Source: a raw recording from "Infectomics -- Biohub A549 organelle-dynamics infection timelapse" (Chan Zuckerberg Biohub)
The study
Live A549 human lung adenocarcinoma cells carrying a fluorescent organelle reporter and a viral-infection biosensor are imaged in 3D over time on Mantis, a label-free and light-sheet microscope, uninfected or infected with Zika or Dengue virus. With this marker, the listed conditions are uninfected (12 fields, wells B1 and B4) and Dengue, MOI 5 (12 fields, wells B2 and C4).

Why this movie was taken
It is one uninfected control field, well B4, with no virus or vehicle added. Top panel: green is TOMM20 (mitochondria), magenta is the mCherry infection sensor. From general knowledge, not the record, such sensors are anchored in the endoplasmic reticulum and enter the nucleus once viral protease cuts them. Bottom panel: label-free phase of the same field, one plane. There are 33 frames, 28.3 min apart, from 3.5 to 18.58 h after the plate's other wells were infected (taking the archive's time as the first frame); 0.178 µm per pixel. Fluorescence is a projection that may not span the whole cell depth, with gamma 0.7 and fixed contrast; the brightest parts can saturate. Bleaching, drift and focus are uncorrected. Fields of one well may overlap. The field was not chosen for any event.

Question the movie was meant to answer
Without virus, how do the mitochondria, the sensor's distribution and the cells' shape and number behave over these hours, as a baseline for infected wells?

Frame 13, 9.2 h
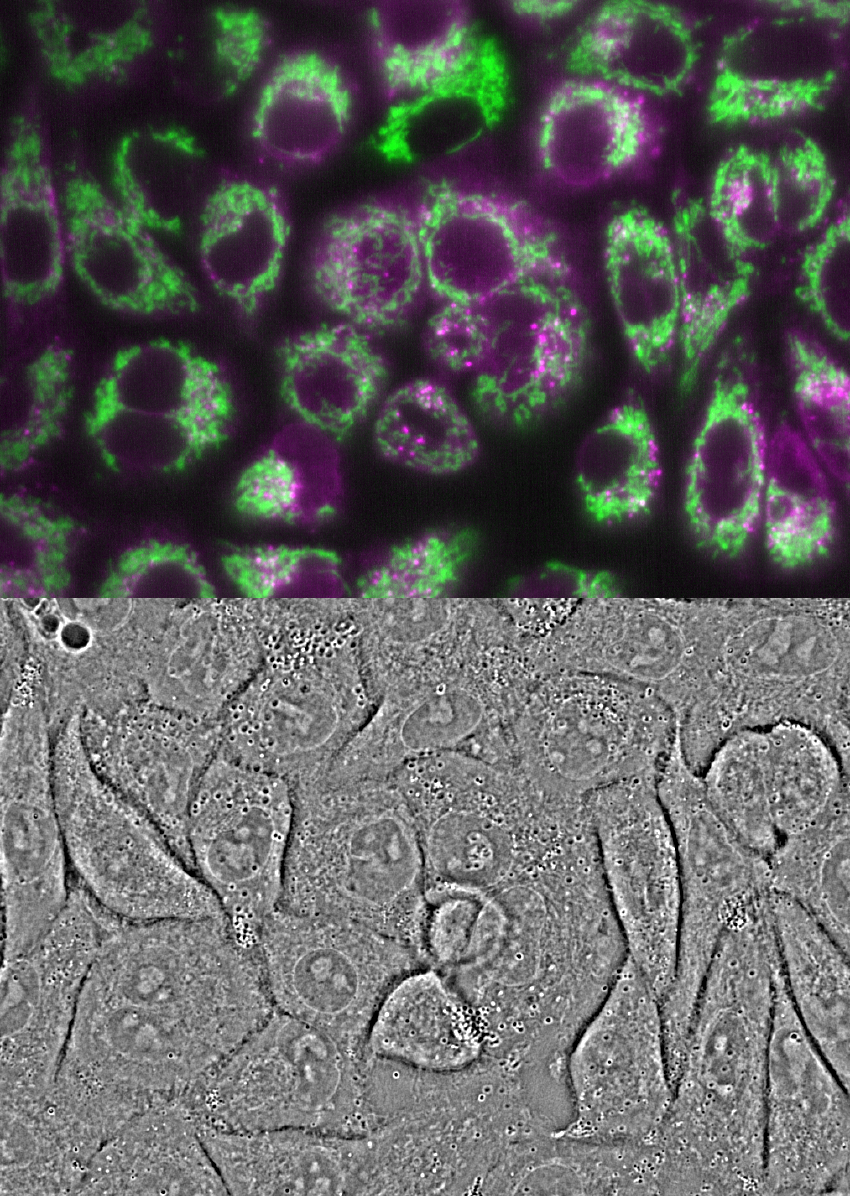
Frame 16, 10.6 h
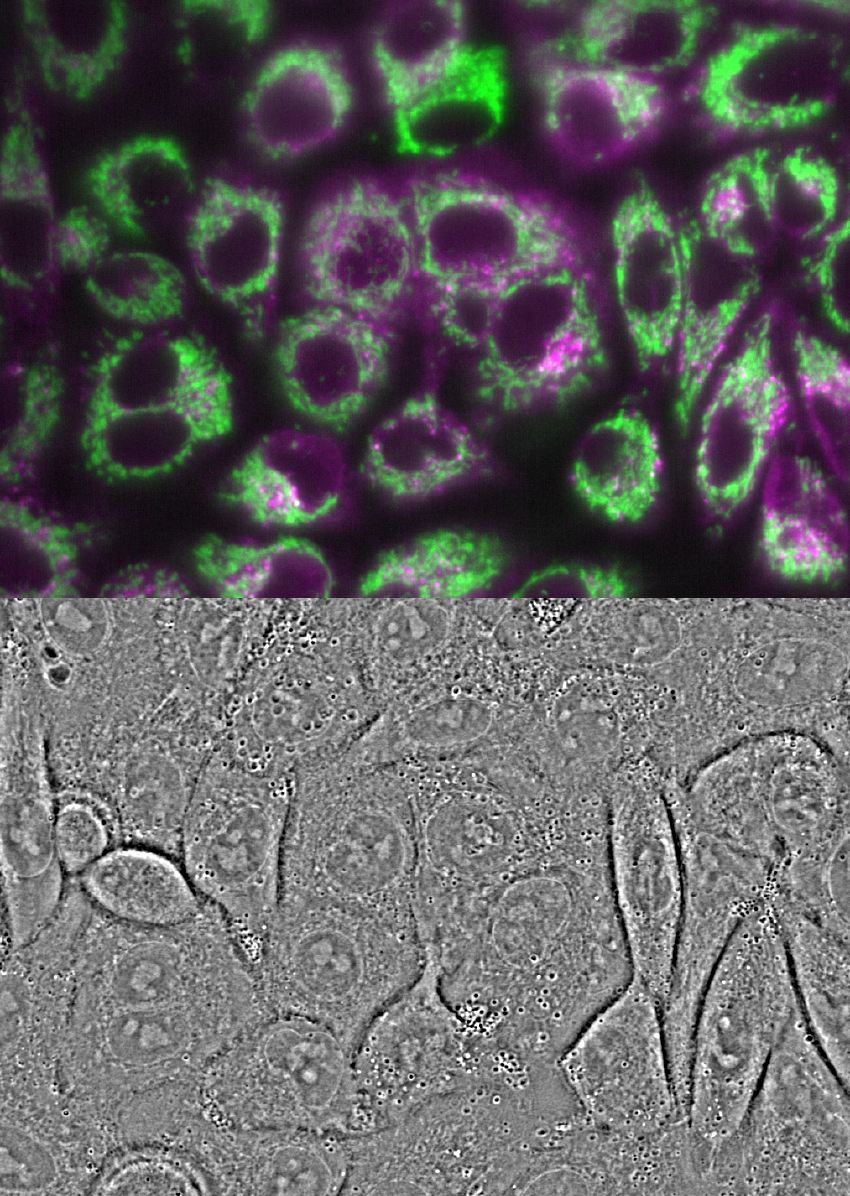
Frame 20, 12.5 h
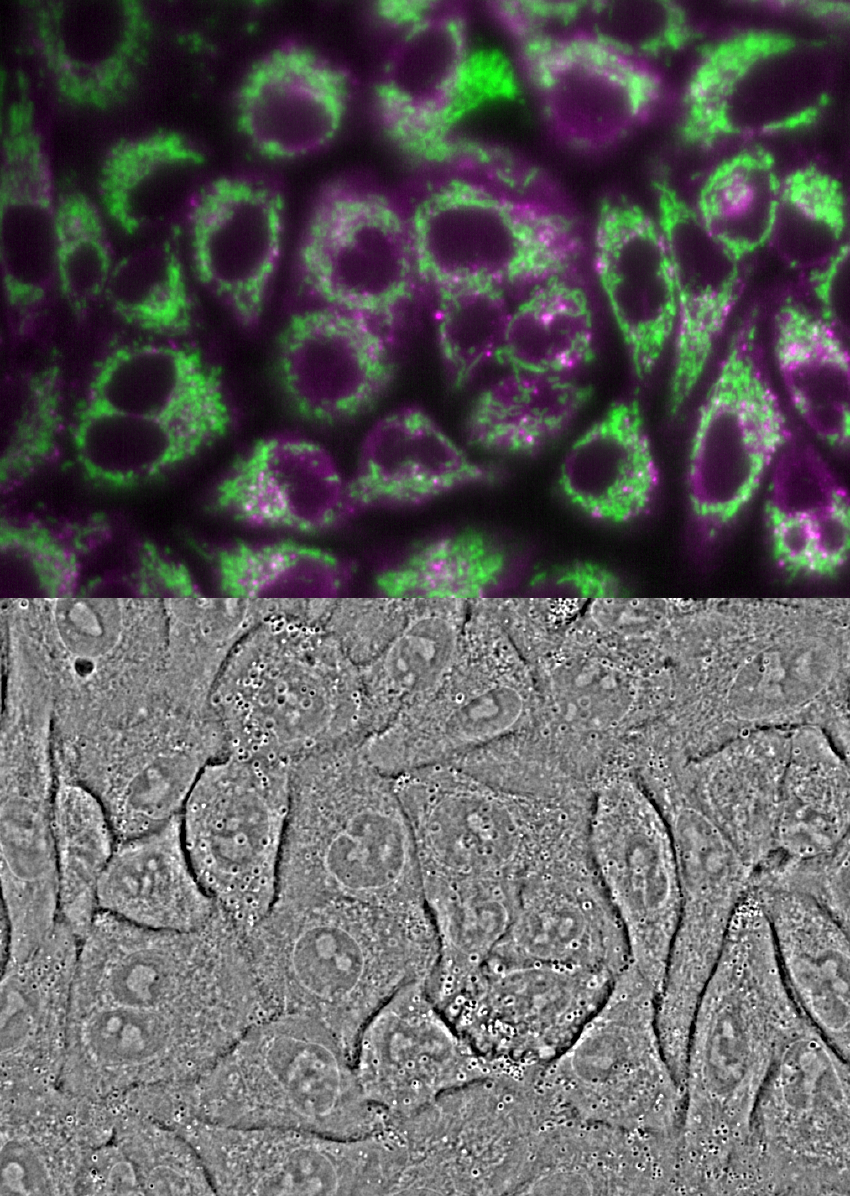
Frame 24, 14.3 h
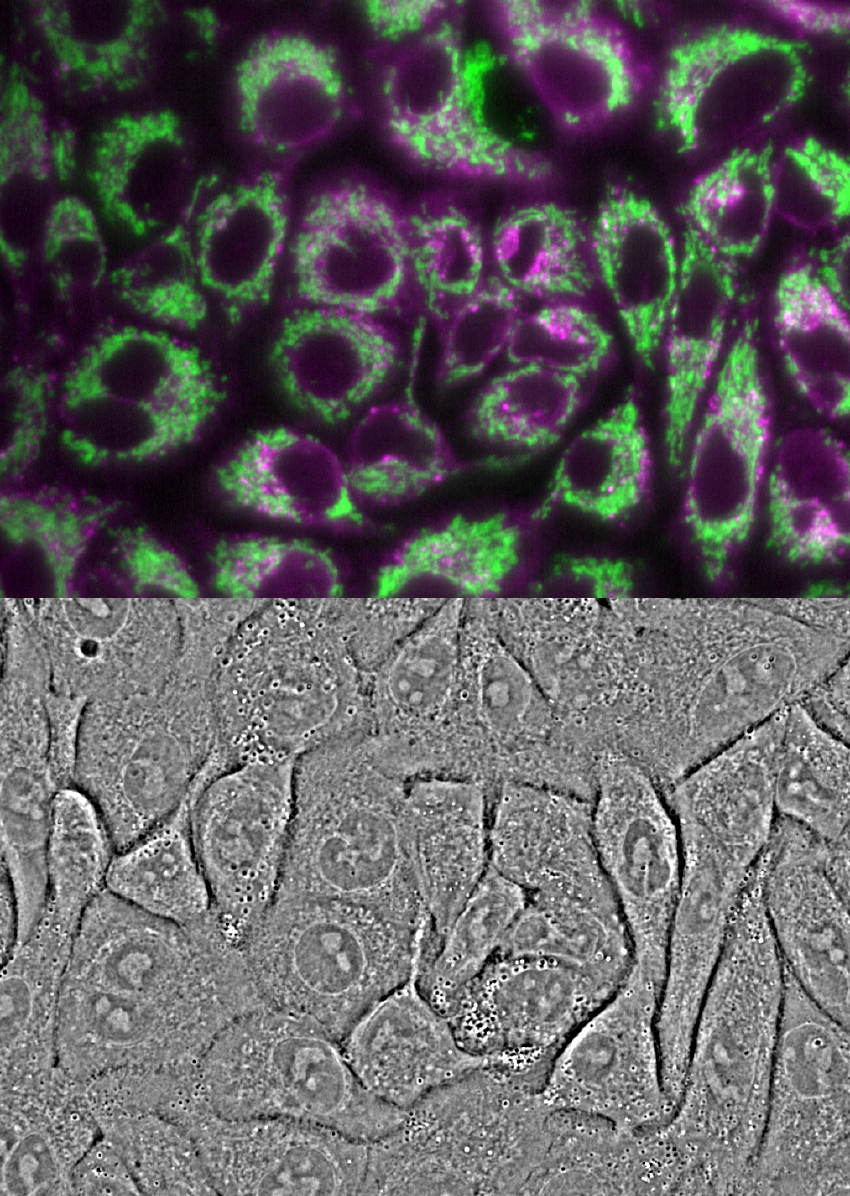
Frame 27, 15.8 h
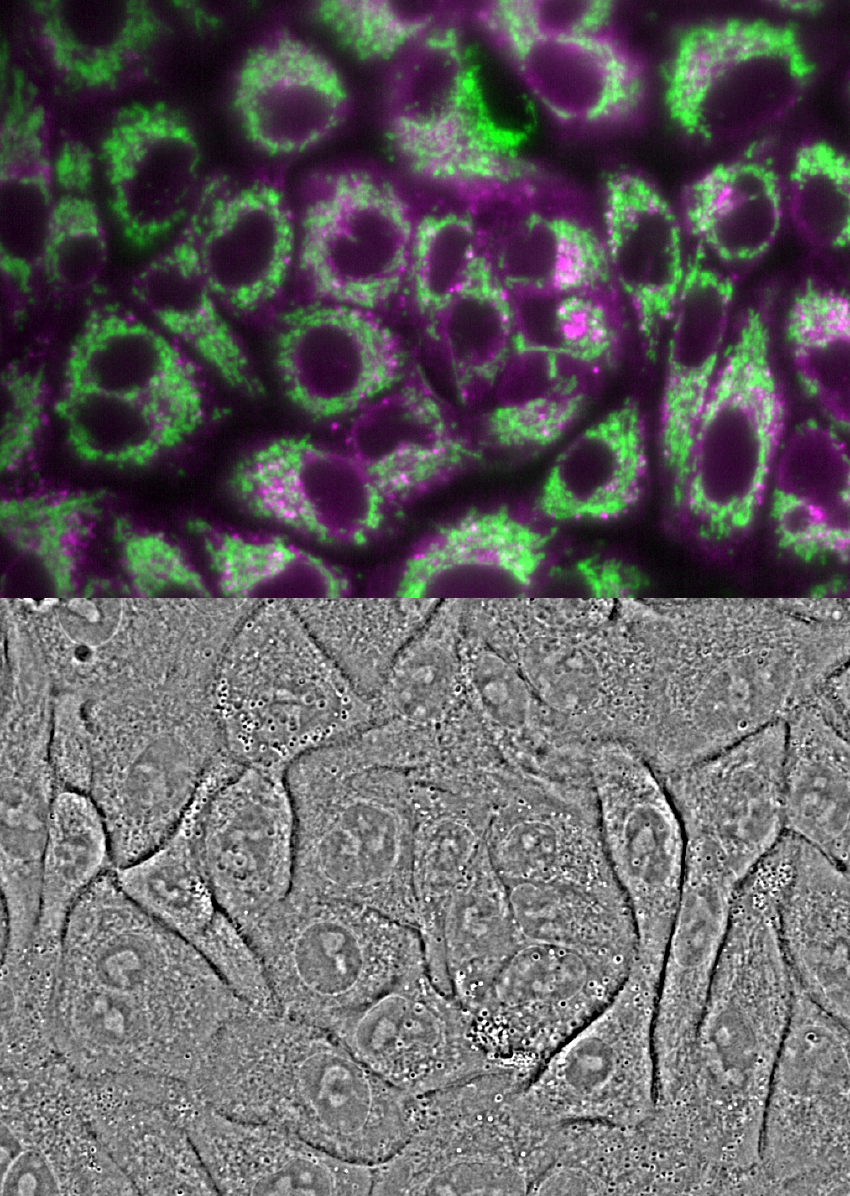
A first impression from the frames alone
Sensor-puncta load or clustering differs between sisters, and the difference can last for hours. Seen: after the 7.7 h division, the left sister carries many sensor puncta, which form one bright juxtanuclear cluster from 8.7 h to about 15 h. The right sister is mostly TOMM20 grains, then a TOMM20 cap with few puncta. In the 12 h pair, the upper daughter has a compact cluster and the lower has scattered puncta. In the 14.3 h pair, the right daughter is clearly brighter. Known: lysosomes can be shared unequally at division in some stem and progenitor cells. Inference: if the puncta are lysosomes holding acid-resistant mCherry, these carcinoma cells may partition degradative compartments unequally. In the 7.7 h and 12 h divisions the mother had one compact cluster before rounding, so one pole might inherit most of it. Different compaction of equal amounts, height, and saturation are the main alternatives.

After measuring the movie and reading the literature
Sister cells can inherit unequal shares of sensor spots
In 9 of 18 measured divisions of these lung cancer cells, one sister showed at least twice as much bright-spot signal from the red sensor while mitochondria were shared more evenly, but chance sharing of a few clumped spots would already give about 5 of 18, and total red signal was that unequal in only 2.

Dividing cultured cells usually hand their sisters similar shares of organelles. In this uninfected control, mitochondria follow that rule while the sensor's bright spots often do not.

Limits first. Full-depth 3D sums could not be made: these are projections that may miss depth, so height could have produced part of the effect. Outlines were drawn unblinded. Random sharing explains much of it: allotting each visible spot by chance gives 5.2 of 18 pairs at 2:1 or worse against 9 seen, and without the two most extreme pairs no excess remains. Total sensor signal is 2:1 in only 2 of 18, so compaction of similar amounts also contributes.

The reader's observation is there. After the 7.7 h division the left sister holds 0.62-0.74 of spot signal in 6 of 6 sampled frames to 12.5 h (seen), though only 0.57-0.60 of total sensor. The 12 h pair differs in spots (0.62-0.76) but hardly in total. The 14.3 h pair is weak. Of eight pairs followed, the same sister leads throughout in seven, mostly for about 2 h; one reverses almost at once.

Across 18 usable divisions in four movies, spots deviate from half by a median of 0.173, TOMM20 texture by 0.057 and area by 0.035; TOMM20 never reaches 2:1 at the standard setting, and at most 3 of 18 under others. The well without sensor has no spots, excluding autofluorescence and bleed-through.

What decides the winner? Spot offset in the rounded mother along the coming axis correlates with the sisters' shares (rho 0.80), survives outline jitter, and holds in the 15 control pairs (0.76) and for total sensor (0.70). Mitochondrial offset gives no comparable result. But the side is right in only 13 of 18 pairs, and in 7 of the 9 unequal ones; the named 12 h pair is a failure. In the main movie alone rho is 0.37 (n 6). With a clear offset it is right in 10 of 11, a cut chosen afterwards. Division axes do not aim at the cluster.

I therefore favour passive sharing of a few clumped vesicles. That they are lysosomes is an inference from mCherry's known persistence there; mechanism and consequence are untested. Regulated asymmetric inheritance is not supported.

The record has no paper. Unequal lysosome inheritance is published for human neural stem cells, and unequal endosome inheritance for a neuroblastoma line (abstract only). What remains new is a carcinoma example and the position forecast, pending 3D sums with a LAMP1 label.

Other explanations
1. Different compaction of similar amounts. The top-hat favours compact clusters. For: total sensor reaches 2:1 in only 2 of 18 pairs; the 12 h pair's total is 0.51-0.59; pair 6a reverts within one frame. Against: total sensor is still more unequal than total TOMM20 (p 0.008), and 3d, 5d and 5f stay at 0.27-0.38 of total sensor. Diffuse haze dilutes the total, so neither measure is clean. As main cause about 15%; a contributor in most pairs.
2. Height, focus or incomplete projection. For: sisters can sit at different heights and the projection may miss depth. Against: TOMM20 texture is near equal and its share does not track puncta share significantly (rho 0.37, p 0.13). Puncta could still lie at other depths than mitochondria. About 12%; cannot be excluded.
3. Saturation: absent at 7.7 h; present in 5h (732 px), 5d (181), 5f (159). It would mostly hide inequality.
4. Cell size: puncta share does follow area weakly (rho 0.48, p 0.04), and 5f is unequal in size (0.38). Area reaches 2:1 in 0 of 18.
5. Regulated asymmetric division: about 3%. No fate or centrosome readout, no axis bias, small excess over chance.

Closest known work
- Nearest opened: PMC8836802. Human neural stem cells share LAMP1 lysosomes unequally in telophase; with index A > 0.2, 26.5% and 30.2% of divisions when proliferating, 38-40% when differentiating. Here the same cut gives 13 of 18 for puncta and 6 of 18 for total sensor, but also 3 of 18 for total TOMM20. Same: summed intensity per sister, possibly the same organelle. Differs: real lysosome label, z-stack sums, fixed stem cells, link to Notch. Left as new: carcinoma cells, live, and the mother's puncta position as a forecast.
- PMC13475681 (abstract only): CD133 recycling endosomes are inherited unequally in SK-N-DZ neuroblastoma cells, by centrosome age. Unequal vesicle inheritance in a cancer line is thus in print.
- PMC3931630 (opened): mRFP/mCherry keep fluorescing in lysosomes; no division.
- PMC8909281 (opened at matching passages): mitotic lysosome changes; no sister comparison seen.
- PMC9640912 (opened at matching passages): similar ER-anchored flavivirus sensor; no sister comparison seen.

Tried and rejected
- Puncta counts: mostly near binomial (squared z 37.5 over 22 pairs; 28.2 after area correction). Clustered spots are undercounted, so summed intensity was used; the counts do not by themselves support inequality beyond chance.
- In all 22 pairs the position correlation is lower (rho 0.68) than in the 18 kept.
- Dropped: B, F, 5c (dim) and C (cut by the edge). E overlaps a neighbour but was kept (0.56). Several ellipses were adjusted by eye to the cells after a first drawing.
- Divisions at edges or with unclear sisters (for example 3e, 3f, 5e) were not measured.
- Spindle bias towards the cluster: not found.
- The 12 h pair as an example of polar inheritance: not supported; its cluster was beside the axis (offset -0.07).
- A check returned nothing; rerun as a check.
- The |offset| >= 0.1 cut was chosen after seeing the data.

